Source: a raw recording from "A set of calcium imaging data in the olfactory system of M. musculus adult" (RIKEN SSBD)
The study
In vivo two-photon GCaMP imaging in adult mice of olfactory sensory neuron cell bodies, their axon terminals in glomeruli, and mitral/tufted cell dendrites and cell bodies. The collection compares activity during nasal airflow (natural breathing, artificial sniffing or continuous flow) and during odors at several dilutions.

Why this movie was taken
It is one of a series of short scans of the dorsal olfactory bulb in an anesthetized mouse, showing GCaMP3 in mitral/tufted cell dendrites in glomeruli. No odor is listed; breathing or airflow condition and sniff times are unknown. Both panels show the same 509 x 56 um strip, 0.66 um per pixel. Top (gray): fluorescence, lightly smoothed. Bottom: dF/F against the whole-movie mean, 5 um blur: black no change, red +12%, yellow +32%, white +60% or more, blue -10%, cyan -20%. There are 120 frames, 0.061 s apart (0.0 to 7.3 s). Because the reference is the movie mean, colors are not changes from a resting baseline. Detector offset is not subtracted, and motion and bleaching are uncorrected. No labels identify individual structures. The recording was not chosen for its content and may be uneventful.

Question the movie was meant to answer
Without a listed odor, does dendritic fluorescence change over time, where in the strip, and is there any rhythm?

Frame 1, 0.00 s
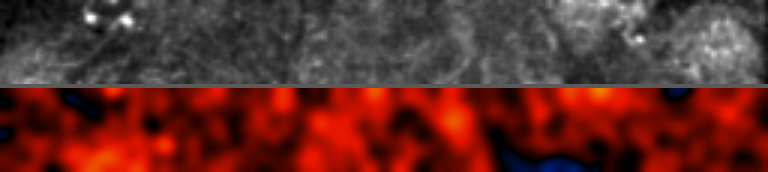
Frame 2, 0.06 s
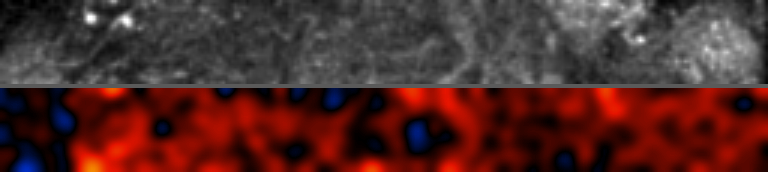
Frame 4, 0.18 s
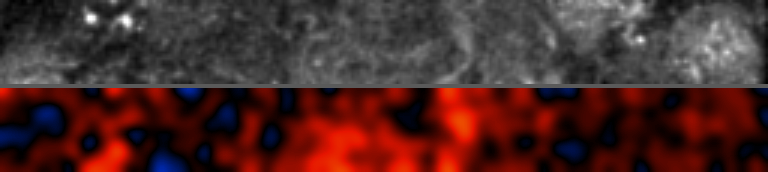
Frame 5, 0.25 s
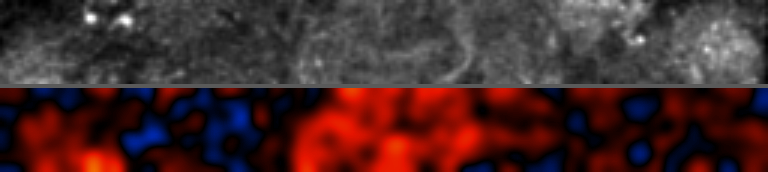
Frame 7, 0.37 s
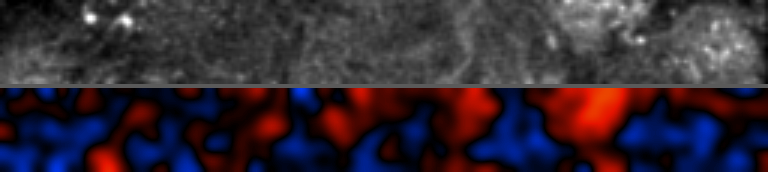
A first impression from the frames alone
Three tuft territories oscillate near 2.9 Hz without a listed odor, in a fixed staggered order. The frames and kymograph show alternating highs and lows about 0.35 s apart throughout the movie. Twenty cycles at the opposite end were measured in the notes. Mid-strip leads the opposite end by about 30 ms and the edge-cut domain follows it by about 70 ms in both halves. Neighbours can therefore have opposite sign: edge-cut high with mid-strip low at 2.88 and 3.50 s, the reverse at 6.44 s. Established knowledge: airflow can drive sniff-locked activity, and glomeruli can prefer different sniff phases. Inference: these are glomeruli with different airflow phases. A breathing bulb that tilts in depth would also give a fixed order. The 30 ms lead is half a frame, so row-by-row scan time could alter it.

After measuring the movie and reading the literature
Smell-circuit patches pulse together, at staggered times
With no odor listed, three patches of a mouse's olfactory bulb brightened and dimmed about 2.9 times a second, probably with breathing (which was not recorded), with fixed delays of about 33 and 95 thousandths of a second behind the middle patch, while a round glomerulus nearby did not pulse at that rate.

What is missing comes first. Respiration was not recorded, nasal airflow was not blocked and there is no calcium-insensitive label. The cause of the rhythm is therefore inferred.

What is seen is solid but narrow: one 7.3 s recording, 21 cycles. Three of three named territories brighten and dim at 2.88 Hz: the left end by 5.9%, mid-strip by 3.1% and the edge-cut domain by 3.3%, against noise of 0.24-0.36%. The clearest glomerulus does not (0.41% against 0.29%). The neuropil gap is weak, not silent (0.65% against 0.31%). Two of two other testable strips carry a 2.80-2.82 Hz rhythm.

The microscope scans rows in turn, and this delay appears in the data as 1.2-2.1 ms per row. After correction, the left end lags mid-strip by 33 ms and the edge-cut domain by 95 ms, in both halves and in 10 of 10 short windows each. The gray panel, without the blur and colour coding, gives 32 and 96 ms. The display therefore did not make the stagger, and row timing did not either. The quarter-cycle lag explains the opposite signs at 2.88, 3.50 and 6.44 s.

The stagger repeats in one of two other strips. There, one region lags by 29 ms in 10 of 10 windows; another lags by about 59 ms less stably, 8 of 10; two are nearly in step. The other strip has only one clear oscillating region.

Brain motion is the serious rival. A sideways shift of 0.05-0.1 um recurs at the same frequency. It predicts mean changes of at most 0.11%, far below 3-6%. One motion axis cannot give three timings. Depth movement combined with a second axis is not excluded: the left end's timing is near that of the motion, and small vertical shifts appear in two active regions. In movie 61 the sideways shift is not uniform.

The proposed meaning, glomeruli with different airflow phases, is partly supported. Borders are unlabelled, timing drifts by about 30 ms within mid-strip, and the edge-cut domain is irregular. Local inhibition, mitral-tufted mixture, depth or calcium kinetics could also set the lags.

Odor-free sniff-locking with differing phases is already published; PMC7378796 is nearest among the papers opened. The probable source, Iwata et al. 2017, concerns mechanosensory phase coding but could not be read. Only the particular lags of this strip remain unreported in what was opened. This is a good, ordinary example of known sniff-locking.

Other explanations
1. Lateral breathing motion as the whole effect: about 2%. A locked shift exists, but it predicts mean change of at most 0.11% and rms 0.24-0.49%, against 3-6% seen; in movie 61 at most 0.11% as well.
2. Axial motion or tilt, alone or with lateral motion: about 9%. Cannot be measured. Against: D is silent, the strip goes active, quiet, active along x, and a single motion axis allows only two timings half a cycle apart, whereas 0, 33 and 95 ms are seen. For: A's timing is near the motion timing; there is also weak locked vertical shift in mid-strip and C (0.034 and 0.054 px vs 0.015 and 0.017), though not in D, which may be brightness leaking into the fit or a second axis.
3. Row-by-row scanning: real, corrected, does not explain the stagger.
4. Blood volume or heartbeat: about 2%; 3-6%, territory-bounded, breathing-range frequency.
5. Intrinsic external-tufted bursting not driven by breathing: about 5%; the shared frequency with tissue movement argues against it.
Within the main explanation, mitral versus tufted mixture, inhibition, depth, or calcium kinetics could set the lags. Remaining few percent: unknown.

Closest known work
Nearest opened: PMC7378796 (passages). Same: odor-free sniff-locking in anesthetized mice by two-photon GCaMP, with a distribution of preferred phases across OSN glomeruli and across tufted and mitral cells. Differs: measured against a flow sensor, OSN terminals and cells and not M/T tufts in glomeruli. Left as new: only the specific lags in this strip.
PMC13116878 (passages): uneven basal glomerular activity partly driven by airflow, awake; no phase.
PMC6597857 (passages): inhalation-linked activity in clean air, under 10% of cells, artificial inhalation; no tuft phase map.
PMC3610170 (passages): respiration-modulated M/T GCaMP2 signal, including in clean air; bulb-wide averages.
PMC5179112 (passages): odor-free respiratory M/T activity and phase; electrophysiology and optogenetics.
Iwata et al. 2017: not in PMC, not opened.

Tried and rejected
Duplicate frames: none in the three strips. Display, blur and detrending: the gray panel gives the same lags, and the same filter leaves D and off-frequencies at noise. Cardiac aliasing: needs a 13.4 Hz heartbeat at 16.3 Hz sampling, above normal mouse rates. Row timing: corrected. A single smooth gradient: a step of about 100 ms at C's border rejects it, but B's drift means that phase is not cleanly piecewise. Bright dots as a calcium-free reference: rejected, because they saturate at 255; one core varies 2.1% and the other 0.2%, so they do not settle motion either way. Motion in movie 61: locked shift is clear in 3 of 6 regions (M, N, R2), in R about 2.8 times background, and not in L or the left margin, so uniform rigid motion is not shown there.

